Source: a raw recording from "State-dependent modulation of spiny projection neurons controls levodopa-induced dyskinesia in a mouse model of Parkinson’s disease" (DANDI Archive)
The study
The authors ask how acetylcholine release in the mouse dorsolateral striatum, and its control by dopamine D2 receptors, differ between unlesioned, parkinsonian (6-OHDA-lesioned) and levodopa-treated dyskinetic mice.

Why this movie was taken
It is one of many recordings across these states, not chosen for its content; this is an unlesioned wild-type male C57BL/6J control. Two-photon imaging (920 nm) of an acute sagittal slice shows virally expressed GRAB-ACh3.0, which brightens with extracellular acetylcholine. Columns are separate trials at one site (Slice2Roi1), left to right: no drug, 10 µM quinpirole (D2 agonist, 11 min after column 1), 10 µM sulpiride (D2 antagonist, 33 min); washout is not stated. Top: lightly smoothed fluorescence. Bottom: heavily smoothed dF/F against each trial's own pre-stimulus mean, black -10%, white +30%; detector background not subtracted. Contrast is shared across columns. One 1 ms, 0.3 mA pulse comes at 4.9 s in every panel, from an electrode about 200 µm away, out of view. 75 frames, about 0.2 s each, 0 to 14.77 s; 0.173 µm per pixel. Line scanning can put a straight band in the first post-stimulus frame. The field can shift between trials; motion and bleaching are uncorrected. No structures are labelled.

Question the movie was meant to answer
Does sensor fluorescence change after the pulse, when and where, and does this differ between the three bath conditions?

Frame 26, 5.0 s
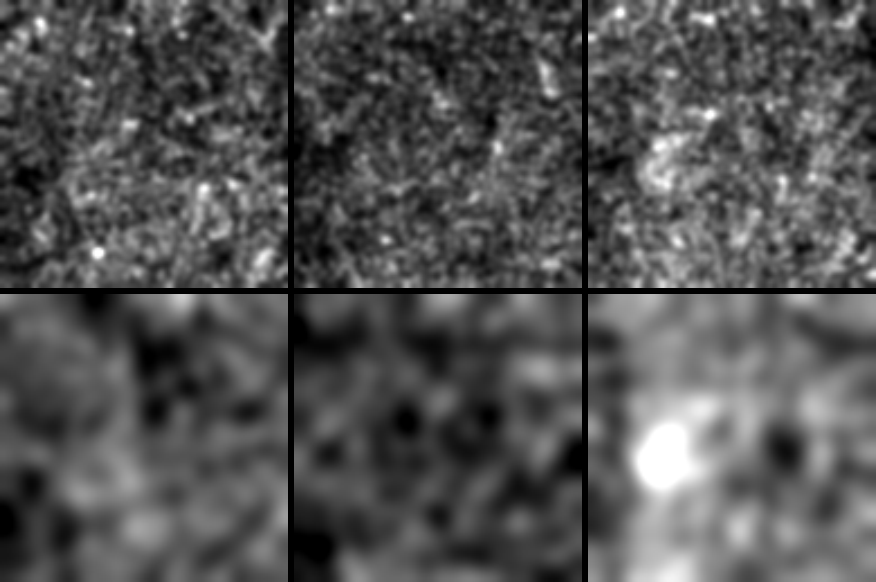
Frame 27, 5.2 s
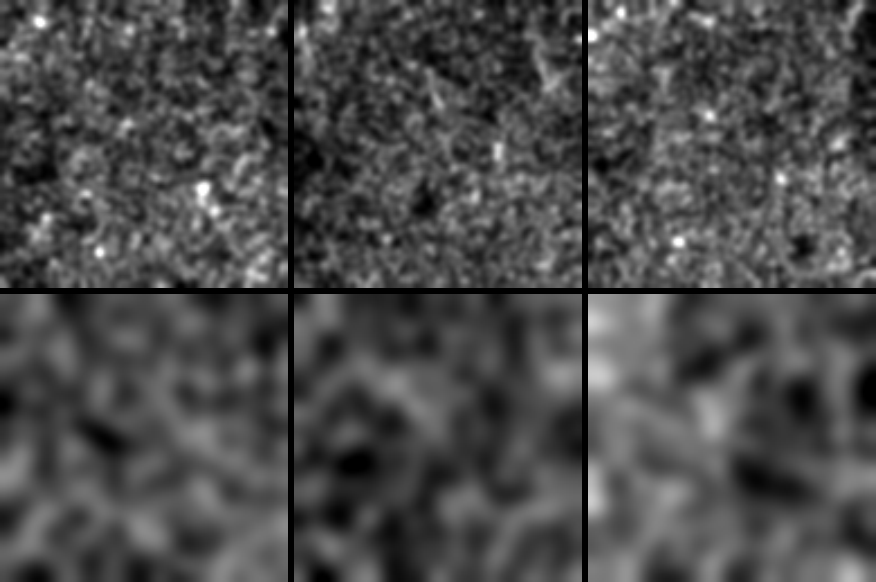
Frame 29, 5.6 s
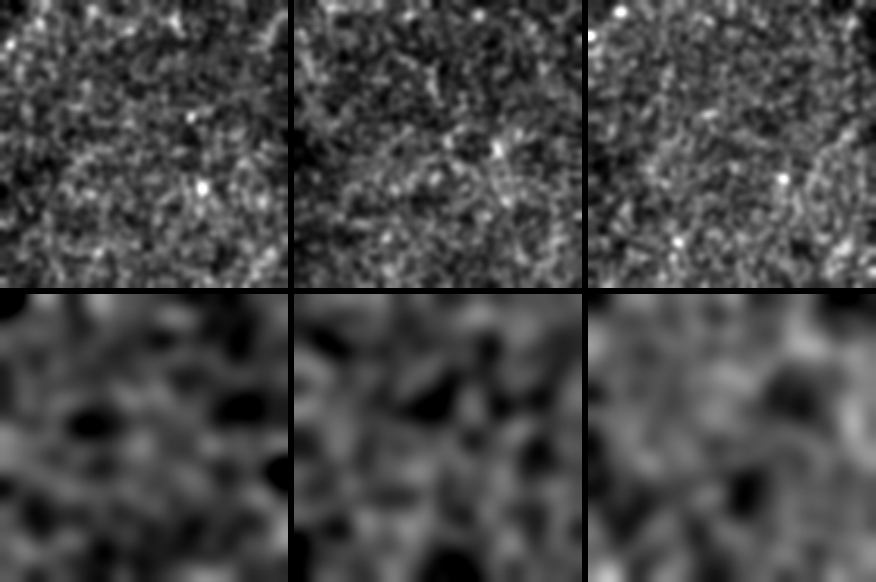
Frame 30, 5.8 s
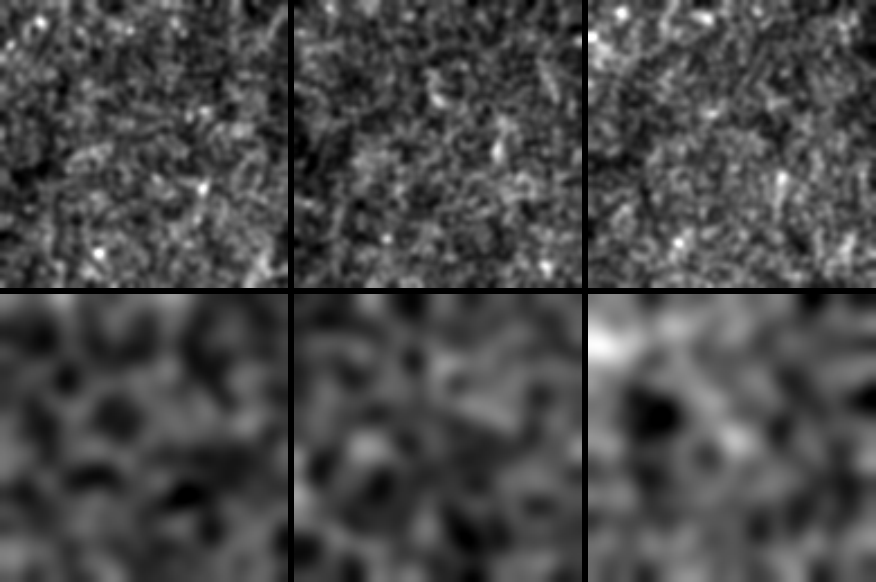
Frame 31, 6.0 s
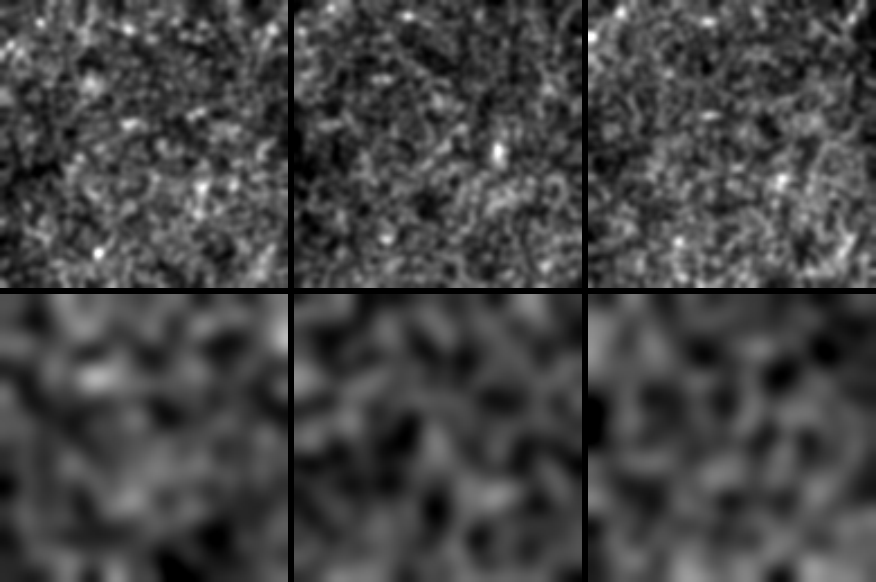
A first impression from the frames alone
A second field-wide acetylcholine rise about 0.75 s after the first evoked peak. Seen in frames: after the first response has almost gone at 5.4 s (about 1.7% by the notes' measurement), the sulpiride field brightens again at 5.6 s and 5.8 s (about 4.2%) and is near baseline at 6.0 s. Brightness is continuous across the frame boundary: the last-scanned side is bright at 5.6 s and the first-scanned side is brightest at 5.8 s, as one short event caught across two scans should look. Established knowledge: a single 1 ms pulse excites axons directly within milliseconds, and acetylcholinesterase clears acetylcholine quickly. Inference: the second rise needs renewed release, perhaps cholinergic interneurons firing together after a shared pause, with D2 blockade unmasking or strengthening it. Spontaneous synchronous firing that happened to follow the pulse cannot be excluded in one trial. The notes mention a similar late shoulder in a drug-free lesioned recording, so loss of D2 tone could be the common factor.

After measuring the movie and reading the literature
Late second acetylcholine bump with D2 receptors blocked
In one trial in a healthy mouse brain slice with dopamine D2 receptors blocked, an acetylcholine sensor brightened after an electrical pulse, nearly recovered, and brightened again about 0.8 seconds later, but a clearly separate second peak was found in only one of six comparable trials in three other mice.

Limits first. The claim needs repeat trials at this site, spikes from cholinergic interneurons, receptor blockers and a no-pulse control; none is available. The model-free repeat test in other mice failed: pooled over six trials, the late rise is 0.41% against 0.44% expected from a decay that only falls (p 0.45).

Seen. In the one unlesioned sulpiride trial, acetylcholine sensor light rose 10.7%, fell to 1.8%, rose to 3.4% and 4.25%, and returned to 1.0%. Because each frame is scanned column by column, frames can be joined into one time trace: the second event is brief, near 9%, about 0.77 s after the first peak. No other 0.2 s stretch of the trial exceeds 2.0%, against 5.5% here, and a falling decay never matched it in 1,500 simulations. The same columns rise and fall, and nothing moved. The two companion trials are flat. 'Field-wide' is too strong: 3 and 5 of 9 tiles exceed 2 SD in frames 29 and 30, led by an upper-left hot spot.

Elsewhere. A separate second peak appears in 1 of 6 no-drug or sulpiride trials, in 1 of 3 single-pulse movies. Fitted with a two-exponential decay, the six trials together show an excess at 0.75-0.80 s (z 4.95; 0 of 2,130 simulations). It survives removal of any mouse, and six dopamine or quinpirole trials show none, though their first responses are small. This shared latency is the best hint of pulse-locking, but a plateau would also fit. The drug-free lesioned shoulder cited by the first reader is a raised tail (p 0.26).

Inferred. Renewed release is likely; a shared pause and resumption of firing is plausible. The nearest paper opened, PMC7547109, reports synchronous pauses of about 300 ms with rebound firing; PMC12187130 reports about 610 ms after a single evoked spike. The latter also reports that the pause is lost in dyskinetic mice, which speaks against one mechanism for all these trials. Coincident spontaneous release is a serious rival: this trial has three unprompted local events and its companions none, although no field-wide excursion above 5% occurs in 140 s without stimulation. D2 dependence is untested, because a proportional second event without drug would be about 1.6%, near noise.

Source. The paper reports a larger signal in sulpiride, scored by area; passages read mention no second peak, and its figures could not be seen.

What would be new is a delayed second acetylcholine signal after one pulse under D2 block. The authors' second trial per condition is the quickest test.

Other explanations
1. Spontaneous release coinciding with the pulse (about 35-40%). For: one trial; the signal is patchy; three unprompted local events in this trial and none in its two companions, so sulpiride or time in the bath raised local activity; the lesioned drug-free trial of rec_16137395 has 3-3.5% field-wide blips about 1.8 and 2.5 s after its pulse. Against: nothing as large field-wide in 140 s.
2. Slow decay or plateau (about 5% here). Rejected in this trial, but sufficient for 5 of the 6 other trials (p 0.26 to 0.81).
3. Noise, motion, focus, scan or display artefact (about 5%). Against: checks.
4. D2 block as cause: untested. The no-drug first response is small (0.2 s mean 3.35% against 11.4%), so a second event in the same proportion would be about 1.6%, where up to 1.0% was seen with running-mean SD about 0.6. A proportional second event is not excluded without drug. Sulpiride also came last, at 33 min, after quinpirole.
5. A local hot spot under changed excitability rather than a network rebound: fits the upper-left focus, weakened but not excluded by the rise in lower rows.

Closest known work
Nearest, PMC7547109 (opened, passages): one spike in a cholinergic interneuron gives neighbours a synchronous pause of about 300 ms and some rebound firing in slices; D2 agonist suppresses it. Same: pause-rebound, D2-sensitive. Differs: spikes, shorter delay, no acetylcholine imaging. 
PMC12187130 (opened, passages): pauses of about 610 ms after one thalamically evoked spike; sulpiride effect limited to pauses after 4-spike bursts; pause absent in dyskinetic mice. Differs: no second release. 
PMC5993868 (opened, passages): pause and rebound in vivo; model in which D2 current can reduce rebound. 
PMC13449880 (opened, passages): slice GRAB-ACh after one pulse fitted by one-phase decay. 
PMC13320840 (opened, passages): evoked GRAB-ACh3.0 falls to baseline within a few seconds, no second peak in passages read. 
PMC10611775 (opened, passages): acetylcholine waves in vivo; rebound spiking can trigger dopamine release in slices. 
PMC12871142 (abstract only): acetylcholine dip-rebound in vivo. 
Left as new, if it repeats: a delayed second acetylcholine signal after one pulse in a slice under D2 block.

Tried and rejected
Could processing make it? No sign: no averaging over trials or depth; the mean is over single raw frames, with smoothing within a frame only, fixed contrast, about 1.5% of top-row pixels clipped black and 0.02% white. Choosing this trial after seeing it is a real selection risk. Unsubtracted background only scales dF/F down.
Went against the reading: pooled rise p 0.20 and 0.45; sulpiride-only pool p 0.20, drug-free pool p 0.76, and individual p 0.26, 0.54, 0.75, 0.81, 0.40. Dropping rec_16137395 gives p 0.007 or 0.046, but is post hoc. One dopamine trial (rec_16137396) also shows a late z near 2. The main no-drug trial is slightly negative (z -0.5 to -1.1). The hot spot carries much of the signal. Other: column-gain and motion artefacts rejected. Burst no-drug traces rise late to 2-4% after near-zero, but overlapping pulses make this no repeat. The first call-18 script stopped early; the missing part was rerun in a check.

